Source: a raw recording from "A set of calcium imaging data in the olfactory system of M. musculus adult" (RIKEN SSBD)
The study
In vivo two-photon GCaMP imaging of the adult mouse olfactory system (sensory neurons, their axon terminals in glomeruli, and mitral/tufted cells), comparing activity during nasal airflow and during odors at several dilutions.

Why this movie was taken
It is one trial of a series pairing two odors (guaiacol 1:1000, acetophenone 1:100) with periodic or continuous airflow. Here the odor is acetophenone 1:100 with continuous airflow (odor and airflow are inferred from file labels; the odor itself may be pulsed). The signal comes from mitral/tufted cells, inferred to be their dendrites in glomeruli; GCaMP variant not recorded. Both panels show the same 509 x 24 µm strip. Top: fluorescence in gray, lightly smoothed. Bottom: dF/F against the mean of 47-52 s, blurred: black no change, red +30%, yellow +80%, white +150% or more, blue -25%, cyan -50%. 207 frames, 0.106 s apart, each the mean of 3 scans, cover 47.0-68.8 s of a 76 s recording. Stimulus times are not recorded; onset near 54 s is only inferred from sampled trials of the series. No motion or bleaching correction; detector offset not subtracted.

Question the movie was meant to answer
Does mitral/tufted cell fluorescence change around odor delivery under continuous airflow, and if so where, when and in which direction?

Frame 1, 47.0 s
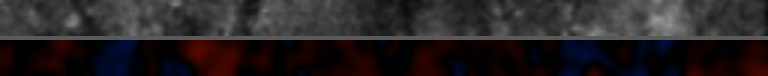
The strip crosses the olfactory bulb's input layer, where mitral and tufted cells probably spread their dendritic tufts within glomeruli. Each glomerulus collects axons from sensory neurons that, as known from other work, express the same odorant receptor. Those axons release glutamate onto the tufts. Depolarization and back-propagating spikes then let calcium in, which GCaMP reports as brighter fluorescence. Periglomerular and granule cells inhibit the same output neurons, so an odor can raise calcium in some glomeruli and lower it in others. Many sensory neurons also respond to airflow pressure. Continuous flow should therefore supply a steady drive without the rhythm of periodic flow, and the trial asks how acetophenone changes activity on top of it.

The mitral/tufted cells now appear to be at baseline, several seconds before the inferred odor onset. Resting fluorescence is granular, with brighter neuropil patches, strongest near one end, separated by dim gaps that may be glomerular borders or vessels. Resting brightness reflects indicator level as well as calcium, so the brightest patch need not be the most active. Small rises and dips, nearly all under 10%, are scattered with no common direction. They could be spontaneous activity, but noise or slight tissue movement would look the same in a single frame.

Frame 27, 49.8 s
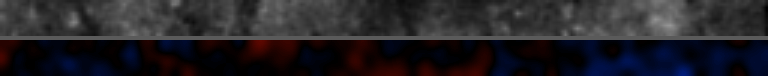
The mitral/tufted cells stay at baseline, with no sustained rise or fall, but their spontaneous fluctuation has some spatial structure. The brightest neuropil patch, about 70 µm wide and so a plausible single glomerulus, is up by about 8% across its width at 48.0 s and again by about 5% at 48.8 s, then 4% below its mean at 49.8 s. At 48.0 s the rise ends at the patch's sharp border while the tissue beyond stays flat. At 48.8 s a second patch near mid-strip is also up.

This adds to the earlier picture of scattered changes: some probably reflect tufts in one glomerulus fluctuating together, since they share sensory input and are coupled through gap junctions and local glutamate spillover, as known from other work. Ongoing airflow drive could contribute. The changes are small and brief, and although landmarks stay in place, slight focus shifts remain possible. An odor response must outlast or exceed this variation.

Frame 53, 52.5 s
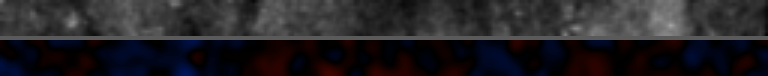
The mitral/tufted cells are still at rest under what is presumably ongoing airflow, and no part of the strip has started a lasting response. The last two moments, 52.1 and 52.5 s, fall just after the reference period, so their lack of a consistent offset suggests that resting calcium is stable and bleaching is slight on this timescale.

The fluctuations remain patch-sized, and neighbours need not agree. The brightest putative glomerulus is about 5% up at 50.7 s and 3% down at 51.6 s, when the dimmer tissue across its border is up by 4%. A uniform flicker in illumination would not give opposite signs, so independent drive to separate glomeruli is possible. The dimmer tissue goes up, down and up again by about 4-6% between 50.2 and 51.6 s. Its lower and later excursions each last several samples and span the territory, slow enough for a fast GCaMP to follow. Spontaneous activity shared within a glomerulus therefore remains plausible, although a slight focus shift could add to it.

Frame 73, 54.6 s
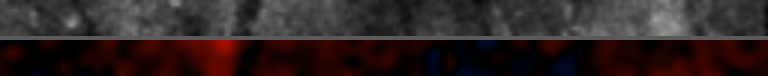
The mitral/tufted cells stay near rest until 54.3 s. A possible odor response then begins by 54.6 s: neuropil about 40 µm wide rises together, reaching about 15% beside a dark gap after being up by about 6% one sample earlier. The rest of the strip is up by only 0-5%. The timing fits the inferred onset near 54 s. If this is acetophenone, sensory axons in that glomerulus are probably releasing more glutamate, and the tufts are admitting calcium as they depolarize.

The rise is already somewhat larger than any earlier fluctuation over this width, including that at 48.0 s, but still small enough that persistence must decide. The far side of the gap does not dip, which argues against simple sideways movement, though a focus change could still brighten the border and the wider strip.

Elsewhere, the brightest putative glomerulus dips by about 8% at 52.8 s and recovers. The dim tissue beyond it is up by about 7% at 54.3 s and more weakly at 54.6 s, but it has fluctuated like this before.

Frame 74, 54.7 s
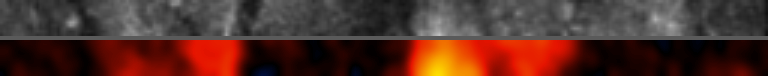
The mitral/tufted cells are now responding, almost certainly to acetophenone, in two separate territories. The rise beside the dark gap has grown to about 30% and extends at about 14% into neighbouring neuropil, roughly 95 µm in all, so it was a real onset. A second territory, about 110 µm wide near mid-strip, goes from flat to about 50% in one half and 30% in the other within 0.1 s, and its tufts brighten plainly in the raw fluorescence. Such a fast, joint rise suggests a volley of sensory glutamate driving many tufts to depolarize and probably spike together.

The tissue between them and the brightest resting patch are up by only 3%, within baseline variation, which rules out a general flicker or focus shift and suggests receptor-specific input. The second territory's uneven strength could mean two adjoining glomeruli, or one with uneven indicator. The first led by only one or two samples, perhaps through stronger or earlier input.

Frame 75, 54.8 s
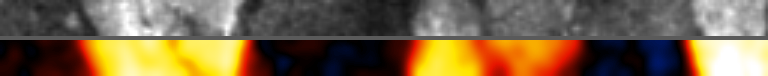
Acetophenone now drives at least three glomerular territories, with the mitral/tufted cells in each admitting calcium in near-synchrony. The newest is the dim tissue beyond the brightest resting patch, which jumps from near baseline to about 150% or more in one 0.1 s sample, across roughly 50 µm up to the strip's end. Its raw fluorescence also becomes among the strongest, so a low baseline is not merely inflating the ratio. These tufts evidently had plenty of indicator and probably low resting calcium, and their earlier fluctuations need not all have been noise.

The territory beside the dark gap more than triples, to about 100% over some 110 µm. Near mid-strip both halves climb together, to about 75% and 47%, keeping nearly the same ratio, so they may share one input and differ mainly in indicator or depth. The different growth of the territories probably reflects differing receptor affinity and local inhibition.

The brightest resting patch stays near rest, about 3% down, within baseline variation.

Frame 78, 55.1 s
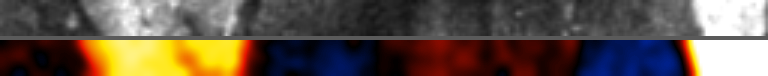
Acetophenone activity is now diverging between glomeruli: some mitral/tufted tufts keep high calcium while others return toward rest. Both mid-strip halves fall in parallel, from about 75% and 47% to 12% and 7% in 0.3 s, losing 40-50% of the remaining signal per sample. That is near the indicator's own clearance speed in fast GCaMPs, so calcium entry has probably almost stopped. The odor itself has probably not ended, because tufts beside the dark gap decline only slowly, from 100-118% to about 75-95%, and those at the strip's end stay beyond the display limit.

Local inhibition could cut this response short, through periglomerular or granule cells or by reducing glutamate release from sensory axons; receptor adaptation is another possibility.

The brightest resting patch drops to about -10% across its width and stays there for three samples, slightly deeper and more sustained than its baseline dips. This makes genuine suppression of resting activity likely. The tissue between the first two territories dips by about 3%. Borders stay in place, arguing against sideways movement.

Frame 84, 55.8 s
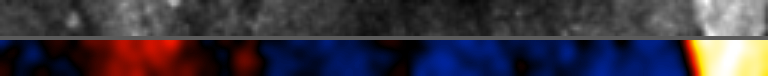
The acetophenone response is now subsiding in every active territory, so drive to the mitral/tufted cells is fading generally. Beside the dark gap, tufts on the gap side fall from about 75% to near rest by 55.8 s. Their neighbours across a dim cleft hold at 70-85% until 55.4 s, then drop to about 20%. These parts are probably two glomeruli: in sister guaiacol trials the far part is driven above 120% while the gap side reaches only about 25%. The falls take roughly 0.2-0.3 s to halve, compatible with GCaMP clearance after calcium entry mostly stops. Tufts at the strip's end dim too but stay near 135%, perhaps because they started highest or still receive input.

In those guaiacol trials, mid-strip tufts stay driven in bouts for about 6 s. Acetophenone is therefore probably still arriving, and adaptation or inhibition explains the decline better than a short pulse.

The mid-strip tufts pass through baseline to about -6 to -10%, joining most unresponsive tissue. This may reflect broad inhibition or loss of airflow-driven activity, though a slight focus shift remains possible. Suppression in the brightest resting patch lapses at 55.4 s, then returns to about -10%.

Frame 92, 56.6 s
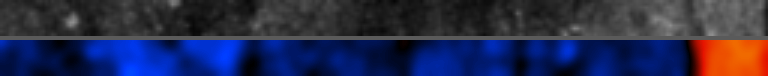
The mitral/tufted cells move from excitation to suppression in the territory beside the dark gap, while tufts at the strip's end remain active. Both halves of the gap-side territory fall below rest by 56.1 s and average about -19% by 56.6 s, deeper than most tissue at roughly -7 to -12%. Indicator clearance should only return the signal to baseline, so resting calcium entry has probably been reduced as well. Recurrent inhibition after strong firing, after-hyperpolarization or less glutamate from sensory axons could explain this, and the confinement to a recently active territory argues against focus drift alone.

The decline at the strip's end is not steady: tufts there fall to about 80%, rebound to about 135% at 56.3 s, then drop to about 45%. The rebound suggests a second bout of input, so drive had not simply ended. The drop halves in about 0.2 s, no faster than the earlier fall beside the gap, so it fits indicator clearance once input pauses. The opposite end and the tissue between the first two territories rise by 6-8 percentage points with the rebound while landmarks hold still, so a weak shared drive, perhaps from airflow, is more likely than sideways movement.

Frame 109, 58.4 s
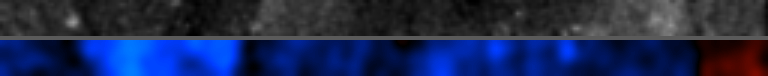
The mitral/tufted cells at the strip's end now show repeated bursts of calcium on a falling trend, while tufts beside the dark gap settle into lasting suppression. The end tufts peak near 100% at 56.9 s, 53% at 57.6 s and 40% at 58.1 s, with troughs falling below 10% by 58.4 s. The rebound at 56.3 s therefore belongs to this series.

The bouts come every 0.6 s, the sniff period of the periodic trials, although no such rhythm precedes the odor here. In sister guaiacol trials with continuous flow, other glomeruli also fire every 0.6 s, only while odor is present. The odor is therefore probably pulsed onto steady airflow, and successive pulses evoke less as sensory input adapts or inhibition builds. Breathing should have been visible beforehand, and sideways position does not follow the bouts. The opposite end and the tissue between the first two territories brighten by several percent with each bout, perhaps a weak response to odor or to disturbed airflow.

The gap-side territory deepens to about -24 to -29% with barely any ripple, and mid-strip tufts reach about -15%. Such persistence, well beyond indicator clearance, favors prolonged inhibition or reduced sensory drive, although slow focus drift could add to it.

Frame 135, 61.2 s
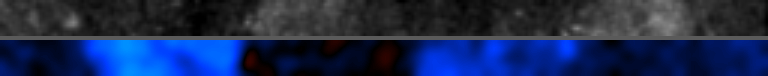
The mitral/tufted cells at the strip's end fire four more bouts and then fall quiet, so the odor pulses have probably ended. The bouts keep the 0.6 s spacing and shrink, with peaks of about 35%, 33%, 26% and 16% between 58.7 and 60.6 s and troughs near rest. The next bout, due near 61.2 s, is absent and the tufts sit at about -10% instead. Sister continuous-flow trials lose their 0.6 s bouts at almost the same time, which favors the end of delivery over gradual failure. A slender process at the territory's border, perhaps a dendrite, responds more strongly (about 53% falling to 31%) and stays above its surroundings in the later troughs, hinting that one cell's input or clearance differs from its neighbours'.

Gap-side tufts hold at -25 to -33% and mid-strip tufts near -15%, with sharp borders, while the unexcited tissue between them returns close to baseline. This match to earlier excitation argues against general focus drift or bleaching, and favors after-hyperpolarization, local inhibition or adapted sensory input. The brightest resting patch, mostly 3-10% below rest during the bouts, steps up to near rest just after the last, as expected if odor-driven inhibition has lifted.

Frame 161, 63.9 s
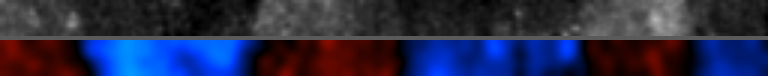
The mitral/tufted cells sort into two groups by odor history: tufts in all three acetophenone-excited territories are suppressed, while the others rise slightly above rest. The end tufts, last to fall quiet, settle at about -13% by 61.6 s and stay there. Gap-side tufts still hold at about -27 to -33% and mid-strip tufts near -14 to -18%, with no clear recovery.

Strong excitation alone does not explain this. In sister guaiacol trials the same mid-strip tufts fire ten bouts, peaking above 100%, yet return to rest without a lasting dip. After-hyperpolarization or recurrent inhibition set only by firing is therefore unlikely. Acetophenone probably removes sensory drive in these glomeruli: in the sister trial with periodic airflow, the excited tufts lose their airflow-locked response after acetophenone, while unexcited tissue keeps it.

The brightest resting patch, the tissue between the first two territories and the opposite end of the strip climb from near or below rest to about +6-9% by 63.9 s. Weaker lateral inhibition from the quiet glomeruli, or stronger airflow-driven input, could cause this. The rise is about baseline amplitude, but it is shared. Sharp borders with unchanged suppressed territories argue against a uniform illumination change; a slight focus shift remains possible.

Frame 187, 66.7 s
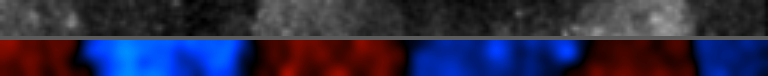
The mitral/tufted cells stay in their divided post-odor state: tufts in the three acetophenone-excited territories remain suppressed, with no clear recovery. Gap-side tufts hold at about -25 to -33%, now more than 10 s after falling below rest, while mid-strip and end tufts stay near -11 to -17%. After-hyperpolarization alone would probably fade sooner, so this persistence favors adapted sensory axons or sustained inhibition, either of which would remove calcium entry that airflow or spontaneous firing had maintained before the odor. In other mice, plugging a nostril lowers resting glomerular calcium signals (PMC13116878), and prolonged odor reduces glomerular responses mainly through sensory neuron adaptation (PMC4585128). This movie cannot separate the two. A lasting focus change is less likely, because the unexcited tissue keeps its fine structure.

The unexcited tissue stays mostly 4-11% above rest, but its parts fluctuate separately. The brightest resting patch falls to about 3% at 65.0 s and 5% at 65.7 s and recovers each time, whereas the opposite end falls near rest at 64.4 and 66.3 s. The rise is therefore best read as a small common offset carrying independent glomerular activity or noise, which makes release from lateral inhibition plausible but unproven.

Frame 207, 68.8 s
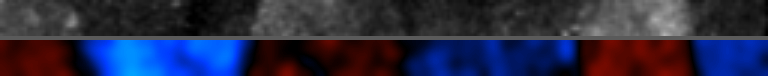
The mitral/tufted cells end the movie still divided, with all three acetophenone-excited territories below rest. Gap-side tufts hold at about -25 to -33%, nearly 13 s after crossing baseline. End tufts stay near -13%, and mid-strip tufts ease slightly, to about -10 to -14%. Whatever lowers their calcium, probably adapted sensory axons or sustained inhibition, outlasts the recording shown, although a small lasting focus change could still contribute.

The unexcited tissue keeps fluctuating separately. The brightest resting patch rises to about 17% at 67.4 s, returns to rest by 68.2 s, then climbs to about 12%. Meanwhile the tissue between the first two territories dips from about 10% to near rest at 67.9 s and returns to 4-7%, although both neighbours remain suppressed throughout. Fluctuations this quick cannot come from a steady release of lateral inhibition, though the small mean rise beneath them could. Spontaneous or airflow-driven activity, or noise, fits the fluctuations better.

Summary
Sensory axons carry odor and airflow signals into glomeruli, where glutamate excites mitral/tufted cells and local interneurons restrain them; GCaMP reports the resulting calcium. Until 54.4 s the tufts showed only small, patchy fluctuations, rarely above 8%. From 54.5 to 54.8 s, three separate territories brightened in quick succession: one beside a dark gap (about 100-120%), one mid-strip (75% and 47% in its two halves) and one at the strip's end (150% or more). Tissue between them stayed near rest, as receptor-specific input would predict. Mid-strip tufts fell to near 10% by 55.1 s and gap-side tufts by 55.8-56.0 s, while end tufts fired shrinking bouts every 0.6 s until 60.6 s, when odor delivery probably ended. Each excited territory sank below rest: the gap-side territory to about -27 to -33%, mid-strip tufts to about -17% and end tufts to about -13%. Only mid-strip tufts eased slightly by 68.8 s. Adapted sensory axons or sustained inhibition probably removed calcium entry that had been maintained before the odor.

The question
The movie largely answers this. Mitral/tufted fluorescence clearly changes, in three territories and in both directions. Excitation begins by 54.6 s beside the gap, spreads to mid-strip at 54.7 s and the end by 54.8 s, and recurs at the end until 60.6 s. Suppression follows in all three and lasts to 68.8 s. The brightest unexcited patch also sits about 8% below rest for most of the odor period and recovers at its end, so inhibition probably reaches it. A second acetophenone trial repeats these patterns, and guaiacol under the same continuous airflow gives a different one, which supports an odor-specific response. Exact stimulus times are still inferred, and without an odor-free trial a part played by airflow disturbance cannot be excluded. Unexcited tissue keeps its place and fine structure, so focus change is an unlikely cause of the lasting dip.

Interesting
First, suppression follows acetophenone excitation in place but is not a simple consequence of firing. After guaiacol, the mid-strip tufts return to rest despite ten strong bouts, and end tufts, also strongly driven, dip only slightly. In the acetophenone trial with periodic airflow, the excited tufts lose their airflow-locked rhythm while unexcited tissue keeps it. Loss of sensory drive fits well; prolonged odor is known to adapt sensory neurons (PMC4585128). My confidence in the pattern is high, in the cause moderate. Imaging sensory axons or glutamate release, with and without GABA blockers, would separate adaptation from inhibition.

Second, end tufts fire bouts every 0.6 s despite continuous flow. The rhythm is absent before and after the odor and appears with both odors, so pulsed odor is the likely pacemaker, rather than breathing or movement. My confidence is high, short of a recorded odor trace. Each bout is smaller than the last, so these glomeruli lose sensitivity from pulse to pulse; varying the pulse interval would measure their recovery.

Third, the gap-side territory probably holds two glomeruli: its parts decay at different times, and guaiacol drives the far part strongly but the gap side weakly. The mid-strip halves instead rise and fall together under both odors and airflow, so they may be one glomerulus with uneven indicator. My confidence is good for the first, moderate for the second. Labeled glomerular borders and an acetophenone dilution series would test both.

